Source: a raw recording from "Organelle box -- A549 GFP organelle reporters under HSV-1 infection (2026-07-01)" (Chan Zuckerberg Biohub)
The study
Live A549 human lung adenocarcinoma cells, each well carrying one GFP-tagged organelle marker, are left uninfected or given mCherry-tagged herpes simplex virus 1 (HSV-1) at MOI 3 and imaged on a spinning-disk confocal.

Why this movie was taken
It is one of 16 fields of the infected well with this marker; 9 uninfected fields come from well A3. Nobody chose it for what it shows, and fields of one well may overlap. Top left: GFP-tagged SLC3A2, a plasma membrane marker, as a maximum projection that may not span the cells' whole depth. Top right: label-free phase, reconstructed from brightfield, one plane. Bottom left: the virus's mCherry, which fills infected cells, one plane. Bottom right: Hoechst (DNA), one plane. There are 7 frames, at 0, 3, 6, 9, 12, 15 and 18 h after virus was added; 0.351 µm per pixel. Cells can move, divide or detach unseen between frames. Fluorescence is shown at gamma 0.7 with fixed contrast, and the brightest parts can saturate. Bleaching, drift and focus are not corrected.

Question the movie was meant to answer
Do the plasma membrane marker, cell shape, nuclei and viral mCherry change over 18 h after virus is added, and if so when and in which cells?

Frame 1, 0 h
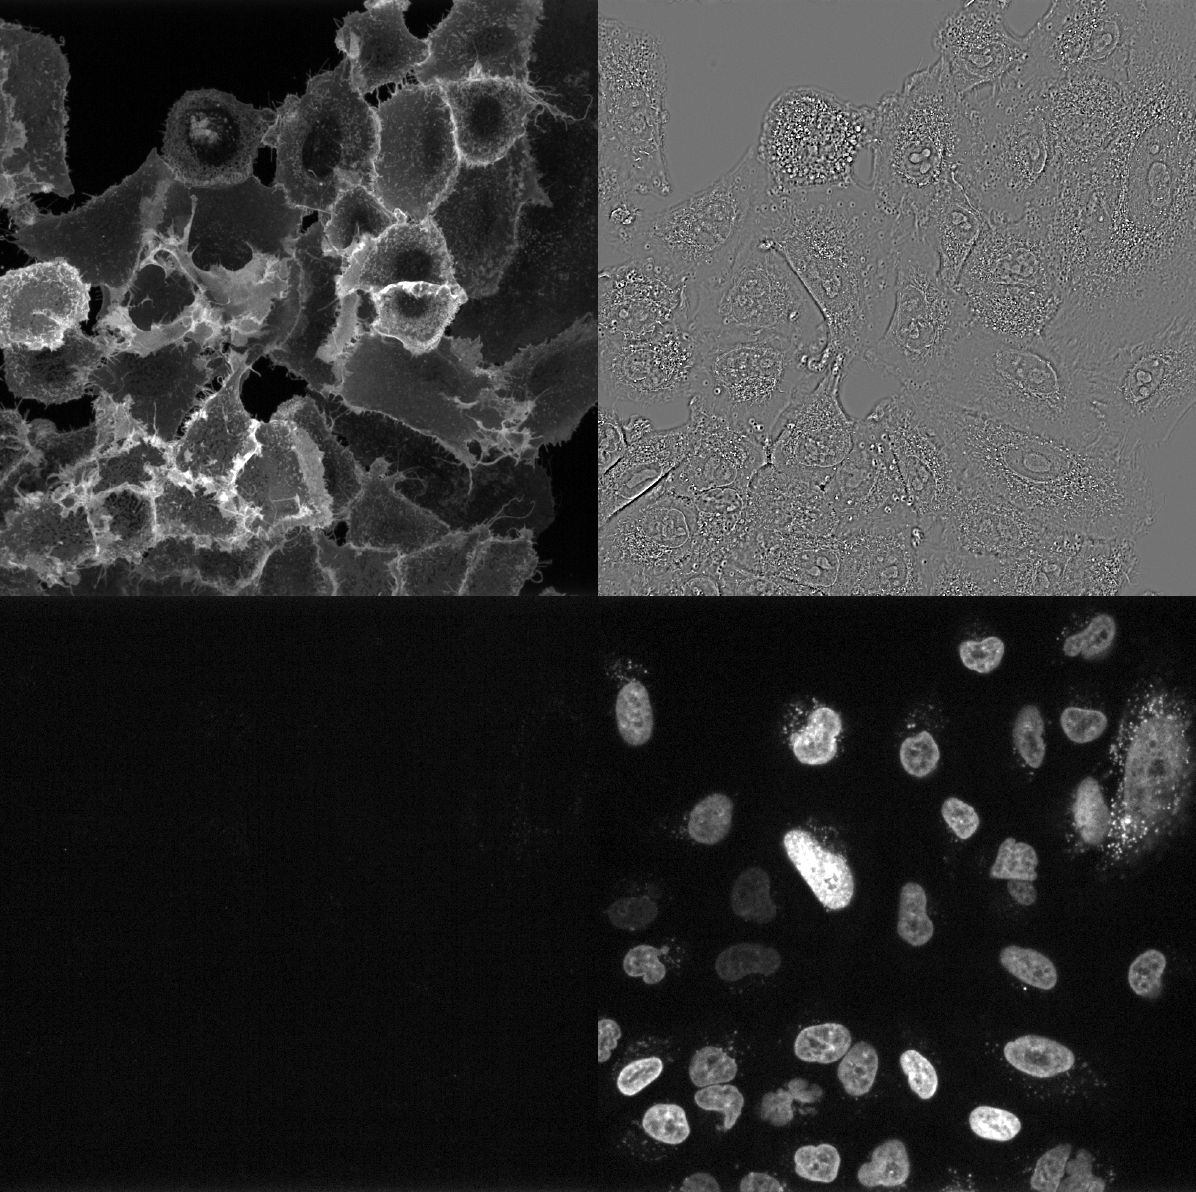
These A549 cells form a patchy epithelial sheet at the moment virus is added, and none yet shows viral gene expression. SLC3A2 (CD98 heavy chain) carries amino-acid transporters such as LAT1 to the cell surface and binds β1 integrins, so its GFP tag outlines the plasma membrane. It is strongest where neighbours meet or overlap and along fine protrusions at free edges, where stacked membrane adds up in the projection; levels differ widely between cells, probably reflecting uneven expression as well as cell height.

Most cells are flat and spread, with nucleoli visible in phase and smooth-edged nuclei with textured chromatin. The population is already uneven: one compact, very granular cell sits at the open gap, a few nuclei are lobed or fragmented-looking, and one is very large. These features cannot be blamed on infection at this time. Hoechst puncta beside some nuclei are probably dye held in lysosomes or other vesicles.

HSV-1 is known to deliver its genome to the nucleus, take over transcription, build replication compartments that displace host chromatin, and remodel the cytoskeleton and membranes. mCherry must be newly made, so its absence says nothing about which cells virus has entered. At MOI 3, about 95% of cells would be expected to receive infectious virus, if the dose is evenly spread.

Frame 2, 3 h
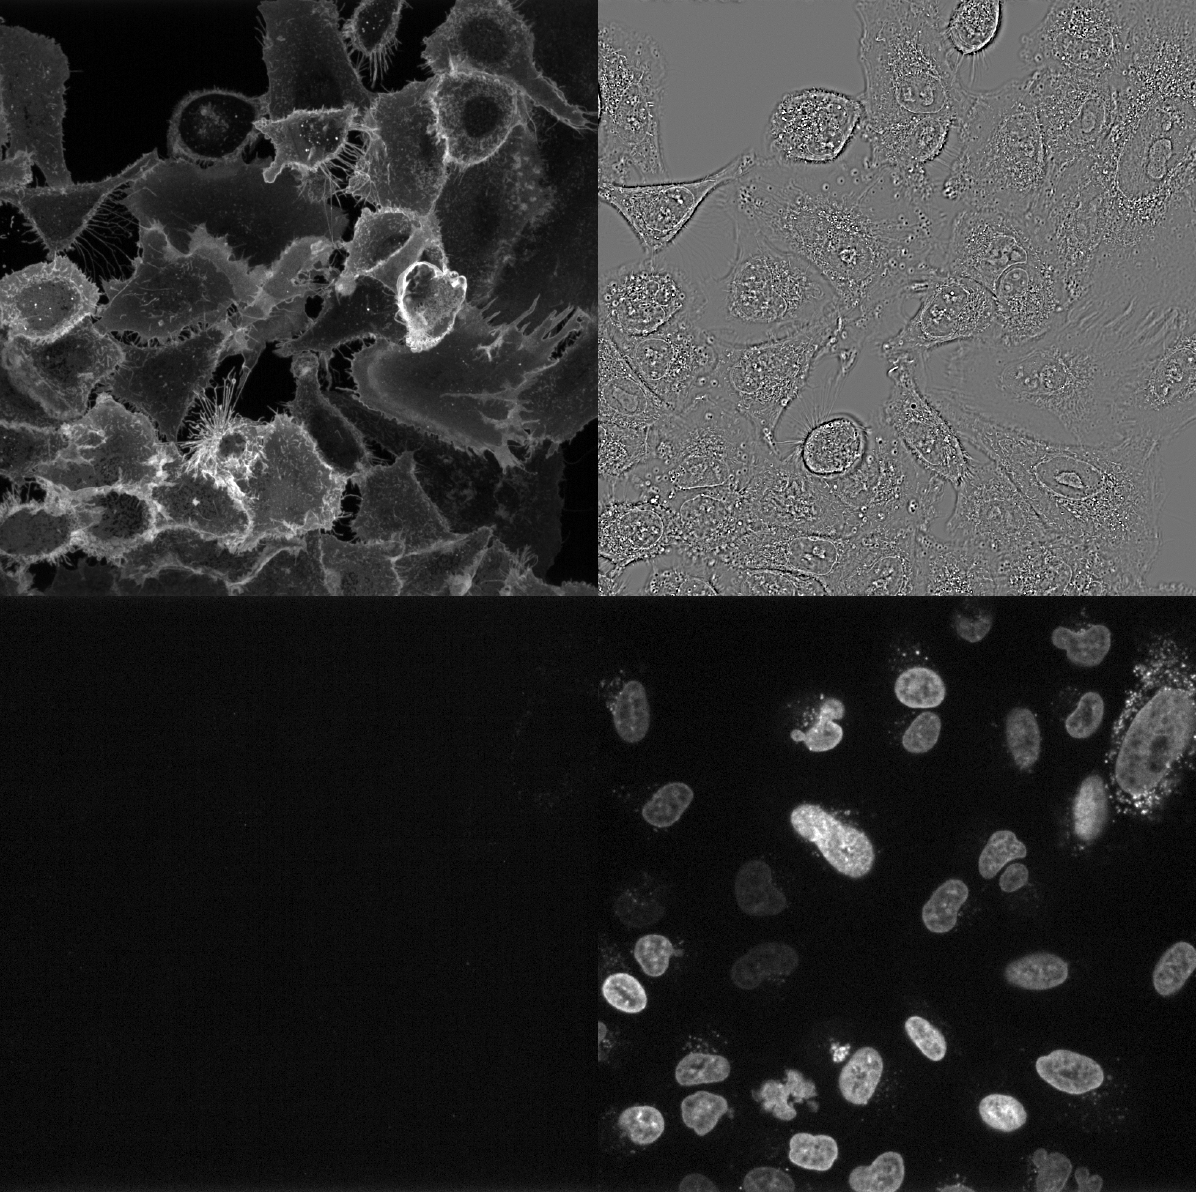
At 3 h no cell yet makes detectable viral mCherry, and no nucleus shows the swelling and pushed-aside chromatin expected of large HSV-1 replication compartments. Virus may already have entered and begun early transcription, below what this reporter shows.

The cells are meanwhile migrating and reshaping. The sheet's gaps shift, one cell at the left free edge contracts to a triangle trailing fine SLC3A2-lined fibres, and another pulls into a compact, intensely marked body as its membrane folds over a smaller footprint. Such behaviour is normal in motile A549 cells, so it cannot be assigned to infection.

One cell in the lower sheet has rounded up, leaving radiating SLC3A2-positive retraction fibres. A small, bright, clumped Hoechst cluster sits where its smooth nucleus probably was. It may be entering mitosis or dying; a single DNA plane cannot decide. The compact granular cell's nucleus has become more lobed, extending its 0 h abnormality.

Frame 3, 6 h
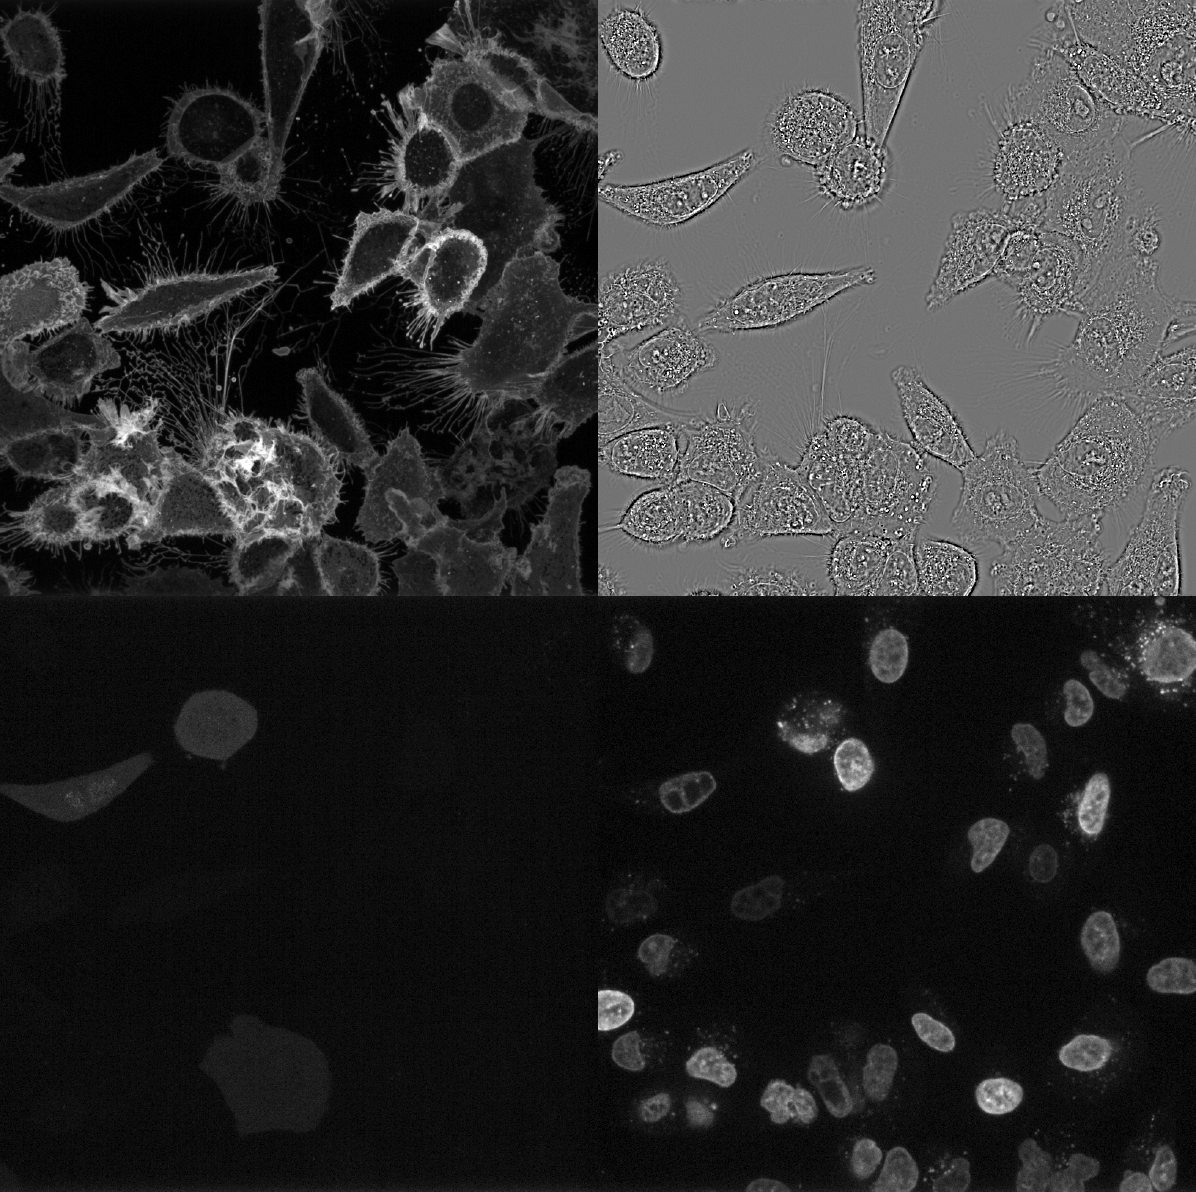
Viral gene expression has become visible in a few cells between 3 and 6 h. mCherry now fills the left-edge triangular cell, the compact granular cell and a broad territory in the lower sheet, with traces barely above background in several others, including the central spindle. The triangular cell is clearest: its evenly textured nucleus now has chromatin pressed into a rim and thin partitions around dark spaces, as expected of viral replication compartments, whose growth and chromatin margination run together in other cells (PMC6832731). The granular cell's Hoechst now forms a crescent with scattered puncta, but its abnormal start makes this harder to attribute.

The lower mCherry territory contains at least two nuclei, one with hollows, beneath tangled SLC3A2-rich folds. Its even filling suggests shared cytoplasm, possibly from virus-driven fusion, though a cell already multinucleate would look alike. A small round body caps it where the rounded cell stood at 3 h, but whether that cell divided, merged or was replaced is unresolved.

Many cells, including mCherry-negative ones, have retracted into spindles or rounder bodies, leaving SLC3A2-lined retraction fibres on bared substrate. Cell cover falls by about 30% in these three hours, while uninfected fields keep or extend theirs. The retraction therefore goes with virus addition and probably reflects infection still below mCherry detection, though a secreted or well-specific effect is not excluded.

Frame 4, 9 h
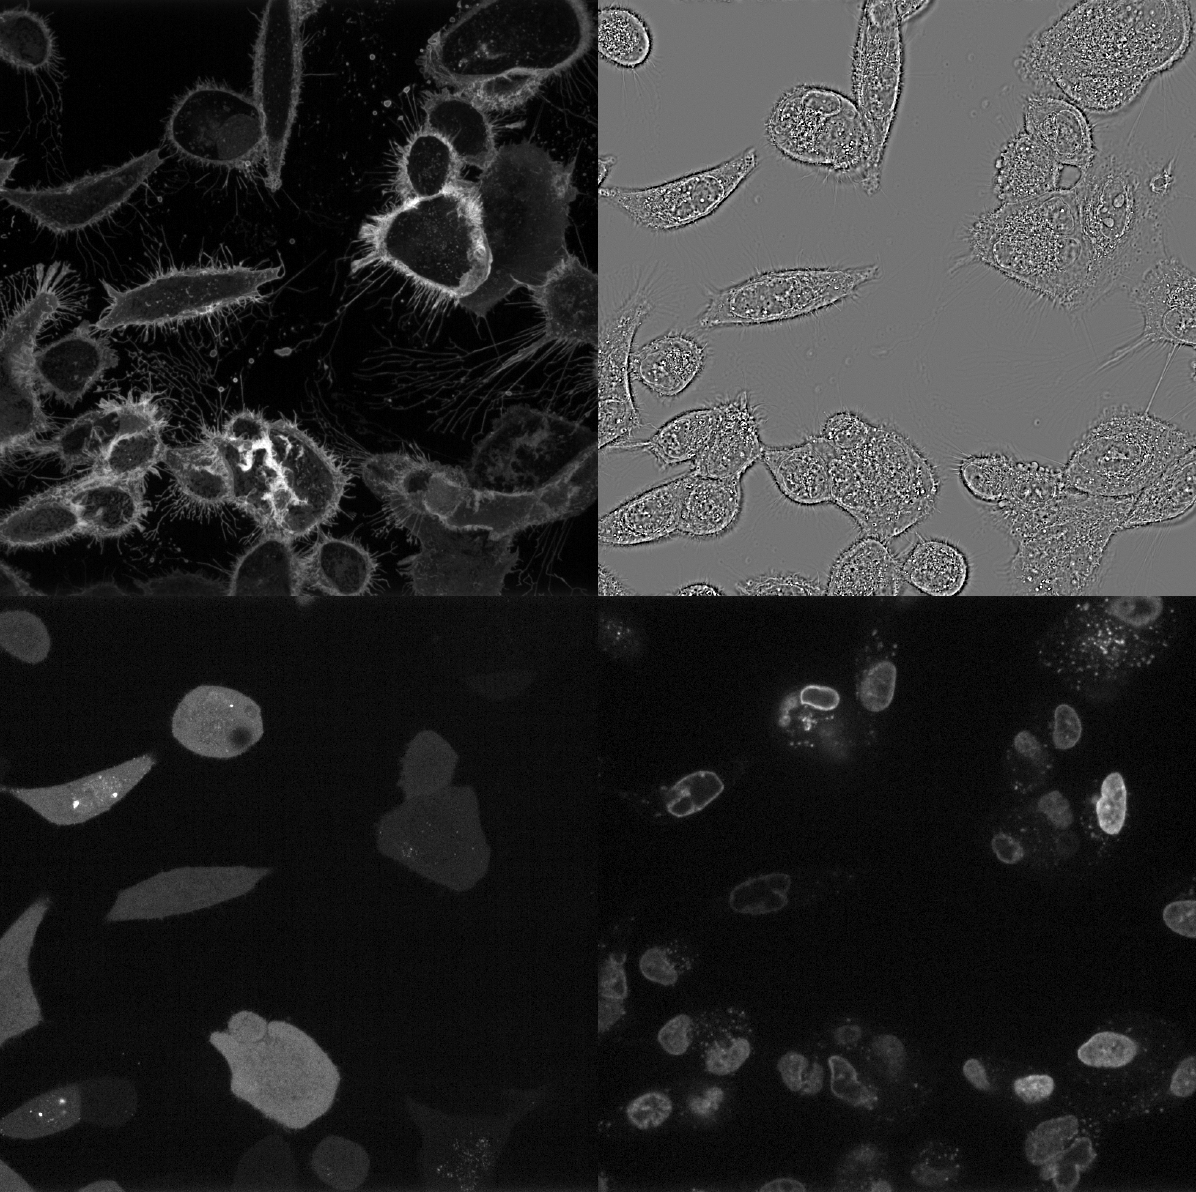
Viral gene expression is spreading through the population and intensifying while the sheet keeps retracting, so that cells now cover less than half the field and most stand apart among retraction fibres. The cells positive at 6 h contain several times more mCherry, and several retracted cells that were negative or barely positive, including the central spindle, have switched it on. Shape change therefore came before clear reporter signal in these cells, favouring infection below detection, although some retracted cells remain negative. Hoechst is now confined to a rim and partitions in the triangular cell's nucleus and mostly to a rim in the spindle's, consistent with expanding replication compartments.

The stronger case for fusion is on the right: two intensely SLC3A2-marked neighbours, both mCherry-negative at 6 h, have become one body with one continuous rim, uniform mCherry and at least two nuclei, with a fainter third. HSV-1 glycoproteins on infected cell surfaces can drive such merging. The cell above keeps its own mCherry level across a sharp border.

The small cell beside the granular one has disappeared. On the side where it lay, the granular cell now holds a round space free of mCherry beneath a disc of SLC3A2. Engulfment fits this better than fusion, which should have mixed the cytoplasm, but a vacuole plus unseen detachment remains possible. In the lower mCherry territory, SLC3A2-rich folds have condensed into a central branching ridge, probably membrane gathered during contraction or fusion.

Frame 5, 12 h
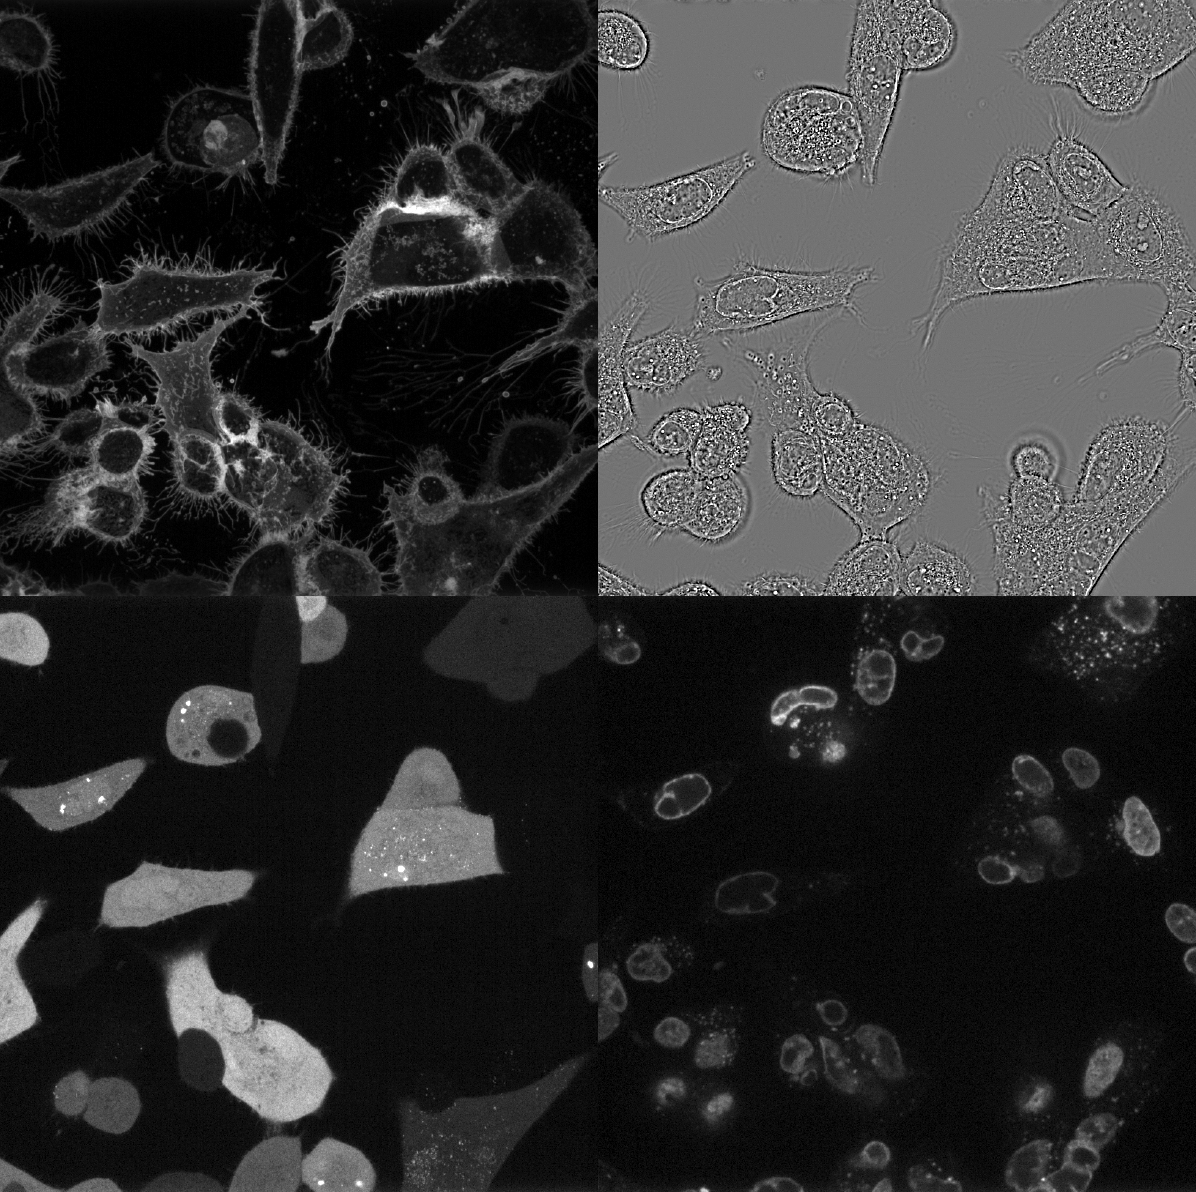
Viral gene expression now reaches most of the population, but unevenly. mCherry is stronger in the central spindle and the right-hand multinucleate body, and newly clear in the tall spindle and the large upper-right cell. The spindle's mCherry has also become slightly higher over the nucleus than in the cytoplasm. The tall spindle's chromatin already forms a rim and partitions while its mCherry is faint, so nuclear remodelling can precede strong reporter signal. The cell with a smooth, filled nucleus beside the right-hand body remains negative.

The lower multinucleate mass has spread a flat, mCherry-filled arm over bare substrate, and its SLC3A2 ridge has loosened into finer strands, so it is still reshaping its surface. A dim cell wedged against it keeps a sharp boundary, showing that contact alone has not merged their cytoplasm. Small SLC3A2-positive spots and rings now lie over the central spindle and the right-hand body, perhaps internalised membrane, although a projection cannot place them inside the cell.

The granular cell's mCherry-free compartment has enlarged, overlapping SLC3A2-rich material and a Hoechst clump. Membrane and DNA together favour an engulfed neighbour, though a swelling vacuole lying over other material is possible. Two lower-left cells that were elongated at 9 h have rounded over clumped Hoechst, suggesting injury, but death is unproven.

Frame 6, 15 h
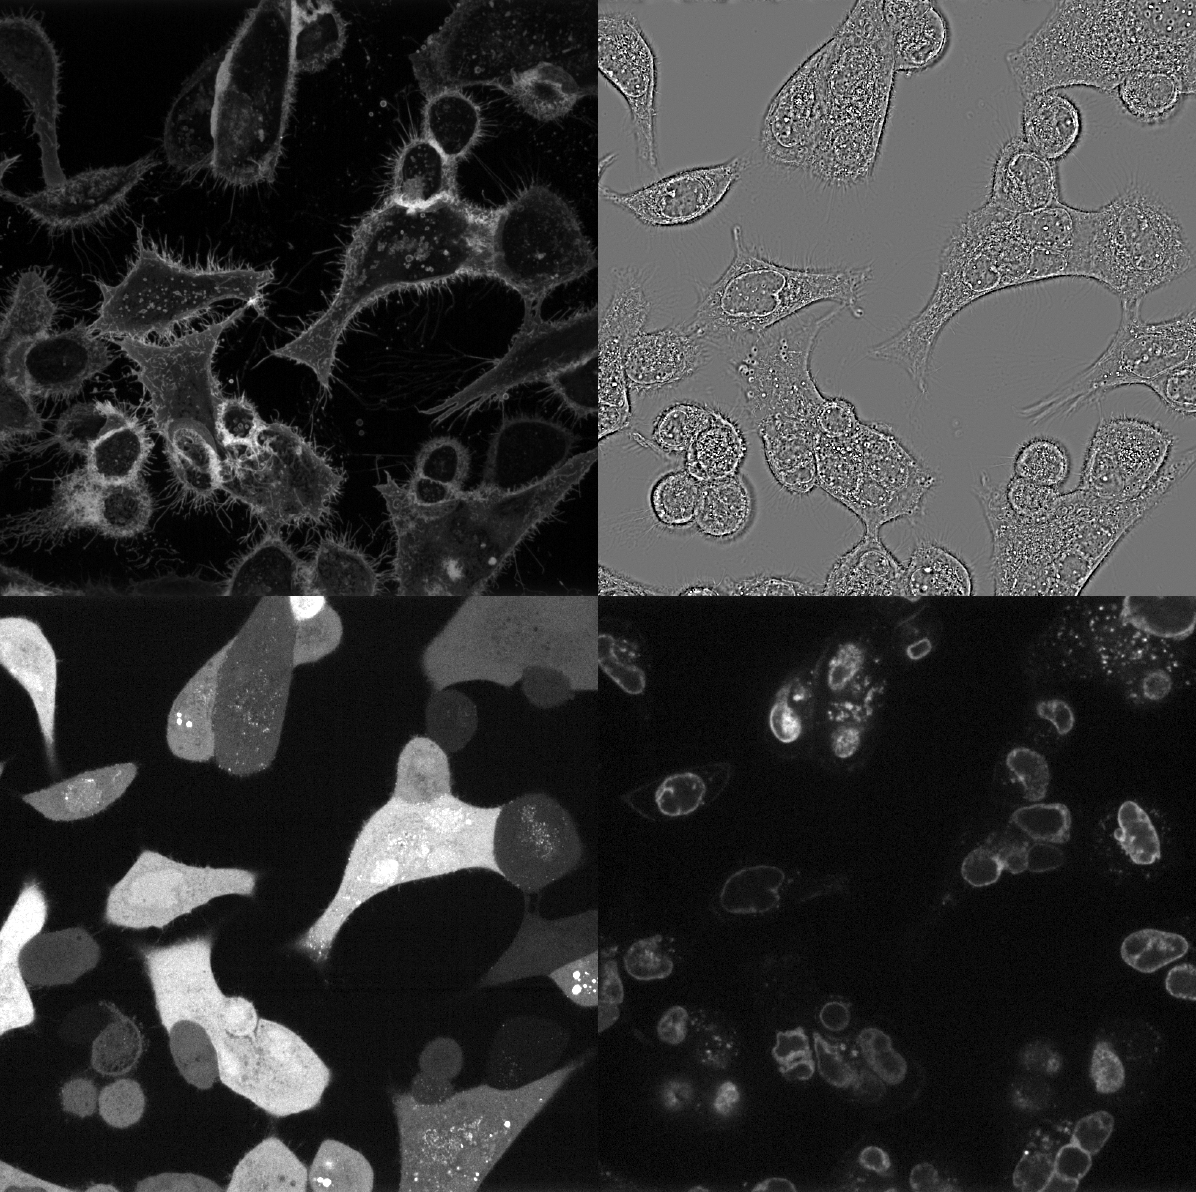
Infection now reaches the late responders, while the right-hand syncytium-like body strengthens sharply. The filled-nucleus cell beside it, negative at 12 h, now makes weak mCherry and its chromatin has moved to a rim and partitions. The neighbour above it has rounded up, with faint mCherry and a chromatin crescent. Both fit delayed or secondary infection. Yet their mCherry steps sharply at the shared borders, as it does around the brightening wedged cell, so most contacts still keep cytoplasm separate.

The body itself pulls out a long tail, with about four nuclei still clustered near its centre. mCherry is now clearly higher over its nuclei, and about 25% higher over the central spindle's nucleus than in its cytoplasm, suggesting that reporter or tagged protein accumulates there. The triangular cell, among the first positive, has brightened only slightly while shrinking, so its net output is probably near a plateau.

The granular cell has lost its mCherry-free compartment and lies against the broadened tall spindle, which now holds two Hoechst bodies. Collapse, expulsion or transfer of the contents are all possible. One rounded lower-left cell, nearly negative at 12 h, now carries mCherry through a grainy interior as well as along an irregular bright edge, so its own expression is likelier than virus bound only to its surface.

